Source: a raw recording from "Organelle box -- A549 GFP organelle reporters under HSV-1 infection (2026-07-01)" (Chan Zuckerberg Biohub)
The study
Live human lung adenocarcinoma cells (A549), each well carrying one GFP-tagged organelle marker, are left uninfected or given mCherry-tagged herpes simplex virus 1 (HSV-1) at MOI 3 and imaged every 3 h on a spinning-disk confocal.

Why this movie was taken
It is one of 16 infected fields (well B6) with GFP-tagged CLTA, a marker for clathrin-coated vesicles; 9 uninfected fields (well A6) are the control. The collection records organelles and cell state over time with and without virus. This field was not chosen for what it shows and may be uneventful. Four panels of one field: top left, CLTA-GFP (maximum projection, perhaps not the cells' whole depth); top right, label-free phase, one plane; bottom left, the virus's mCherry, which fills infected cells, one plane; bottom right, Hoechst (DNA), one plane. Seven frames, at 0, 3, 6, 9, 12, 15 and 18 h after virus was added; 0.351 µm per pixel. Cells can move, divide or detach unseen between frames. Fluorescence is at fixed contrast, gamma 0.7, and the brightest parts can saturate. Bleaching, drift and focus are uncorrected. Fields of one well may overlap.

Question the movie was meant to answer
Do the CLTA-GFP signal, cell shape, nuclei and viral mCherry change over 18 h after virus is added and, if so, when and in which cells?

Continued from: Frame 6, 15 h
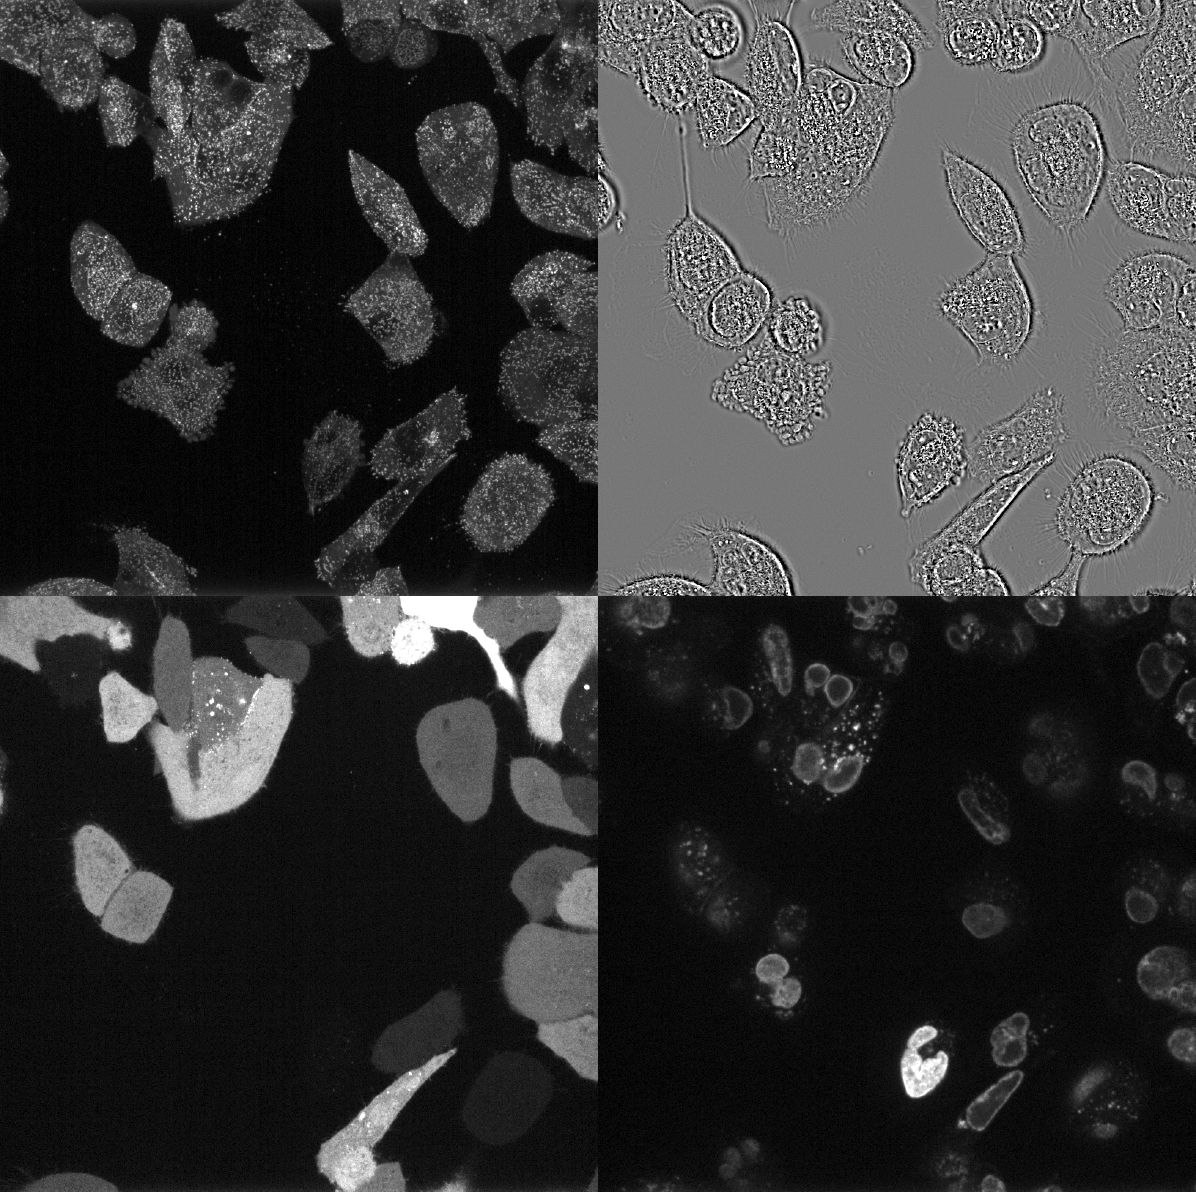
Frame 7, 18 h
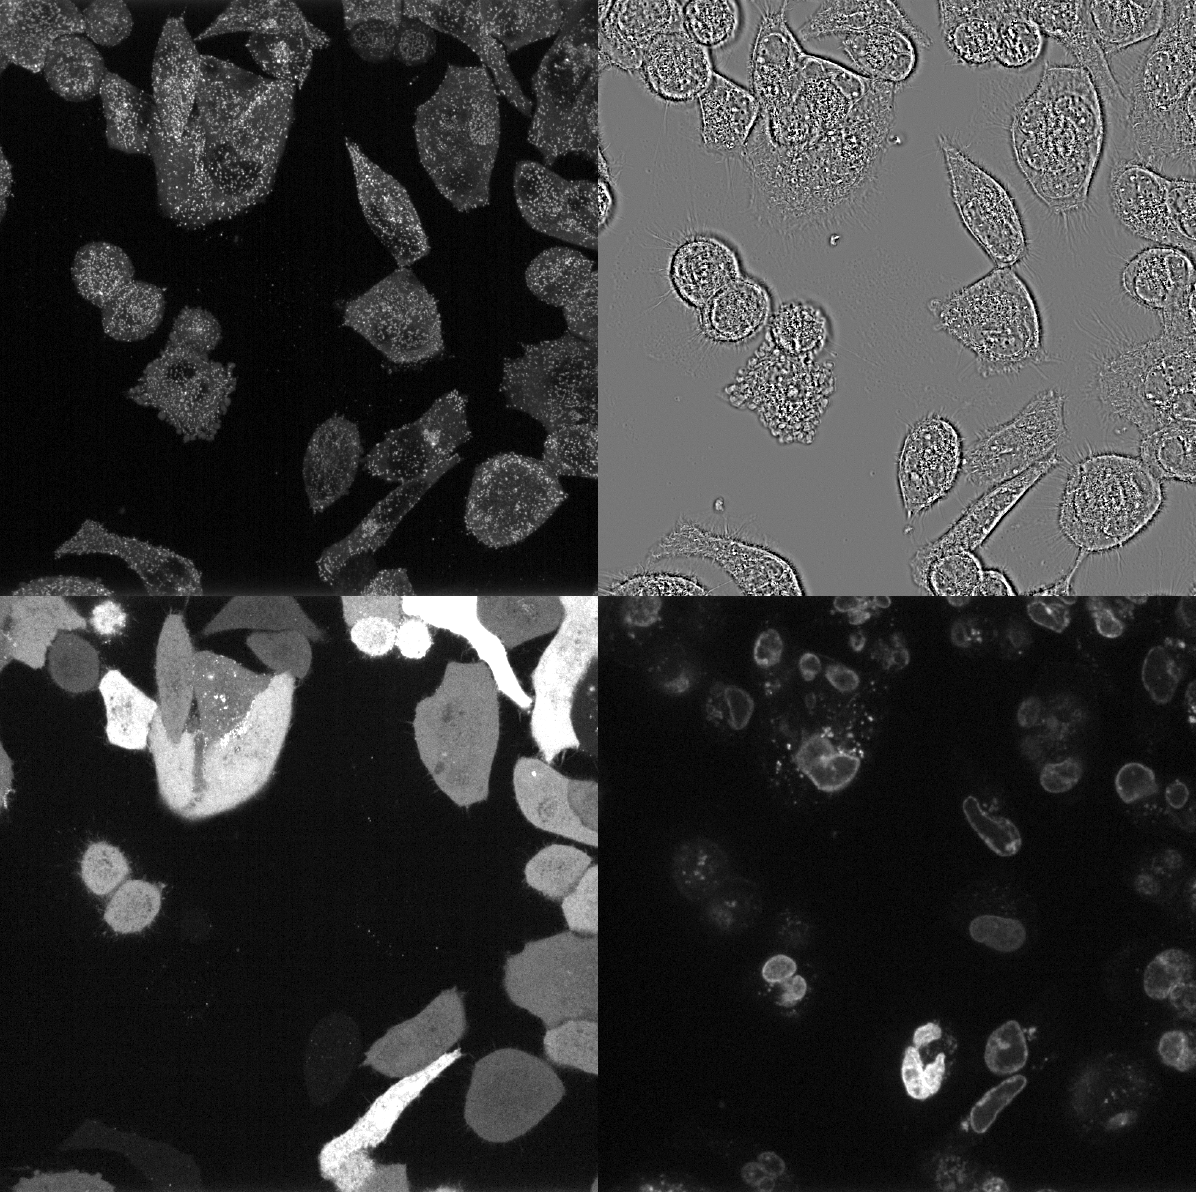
Viral gene expression now reaches nearly all cells, rising proportionally most in those that started late. The spindle cell's mCherry saturates, its two faint neighbours become clearly positive, and a round upper-left cell strengthens. Weak signal appears in the cell with the brightest nucleus, in the balled cell beside the left-hand pair and in the lower-left cell, all of which had contracted by 15 h; in them contraction came before the reporter. The central pair and the blebbed cell remain negative, so infection or expression is still incomplete.

The left-hand pair finishes contracting from ovals into balls, losing its long tether but keeping short fibres, while its mCherry changes little. This probably reflects late cytoskeletal and adhesion loss, but other positive cells stay spread. Retained mCherry argues against widespread lysis.

The brightest nucleus is now more deeply divided into lobes, perhaps by fragmentation, although it was abnormal from the start. The respread central cell keeps its Hoechst rim without mCherry; uninfected nuclei remain evenly filled, so silent or stalled infection is more likely than chance focus.

Clathrin puncta persist even in strongly positive cells, but few keep a compact perinuclear CLTA cluster, whereas most uninfected cells do. The spindle cell's has only partly re-formed, dimmer than at 12 h, and its positive neighbour still holds a clear one, so dispersal is common but not obligatory.

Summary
Clathrin coats, reported by CLTA-GFP, carry cargo from the plasma membrane, trans-Golgi network and endosomes. HSV-1 is known to express its genes in the nucleus and use Golgi and endosomal membranes for envelopment. At 0–3 h the A549 cells were mostly spread in sheets, with clathrin puncta, frequent perinuclear clusters and many already irregular nuclei. Between 3 and 6 h many contracted, leaving retraction fibres, and perinuclear clusters became fewer; cell cover fell from about 78% of the field at 3 h to 44% at 18 h, while uninfected sheets spread to near confluence. Viral mCherry was barely detectable in a few rounded cells at 6 h, then covered about 26, 58, 79 and 85% of cell area at 9, 12, 15 and 18 h. Staggered onset after entry probably explains this, though local spread is possible. From 12 h many nuclei showed peripheral Hoechst and paler interiors, as when replication compartments displace chromatin [PMC6832731]. No mitotic figure was seen after 0 h, although uninfected fields kept dividing. Individual cells could respread. Clathrin puncta persisted, so coats did not disappear wholesale.

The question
Yes: all four readouts change, compared with three uninfected fields. Viral mCherry is absent at 0–3 h, faint at 6 h, unmistakable at 9 h and in most cells by 15 h, with onset and brightness varying between cells. Shape changes strongly by 6 h, before most cells express detectable reporter, and later tracks it poorly: some positive cells stay spread while some negative cells shrink. Nuclei become rim-stained from 12 h, mostly but not only in positive cells; uninfected nuclei show no such progression. CLTA puncta persist, while compact perinuclear clusters grow scarce from 6–9 h and stay obvious in uninfected cells; the spindle cell's loosens at 15 h and only partly returns. Two other fields of the infected well contract, turn on mCherry and gain nuclear rims in the same way. With one well per condition, these changes are associated with virus rather than proven to be caused by it.

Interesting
1. Contraction and fading perinuclear CLTA clusters precede detectable reporter in many cells (6–9 h), and the lower-left cell retracts at 15 h before showing mCherry at 18 h. The uninfected fields make shared imaging stress unlikely, leaving incoming virions, early viral proteins or signals from infected neighbours. ICP0 can dismantle microtubules [PMC2882321], which could loosen both shape and Golgi position; that is a guess. UV-inactivated virus, with tubulin and trans-Golgi markers and full-depth stacks, would separate these.

2. One cell of the upper positive pair gathers mCherry puncta (9–18 h), later lining its border with the brighter partner; Hoechst specks lie in roughly the same region. mCherry may survive in lysosomes after autophagy or uptake from the neighbour. The puncta are clear; their identity is a guess. A lysosome dye, autophagy inhibition and frequent imaging would test it.

3. The central pair stays mCherry-negative through 18 h, although its upper cell has rim-stained chromatin from 15 h while the lower nucleus stays filled; a blebbed cell is negative too. Since uninfected nuclei do not develop the rim progressively, the upper cell probably carries slow or reporter-silent infection, with moderate confidence. Staining for ICP4, ICP8 and viral DNA, with nuclear stacks, would decide.

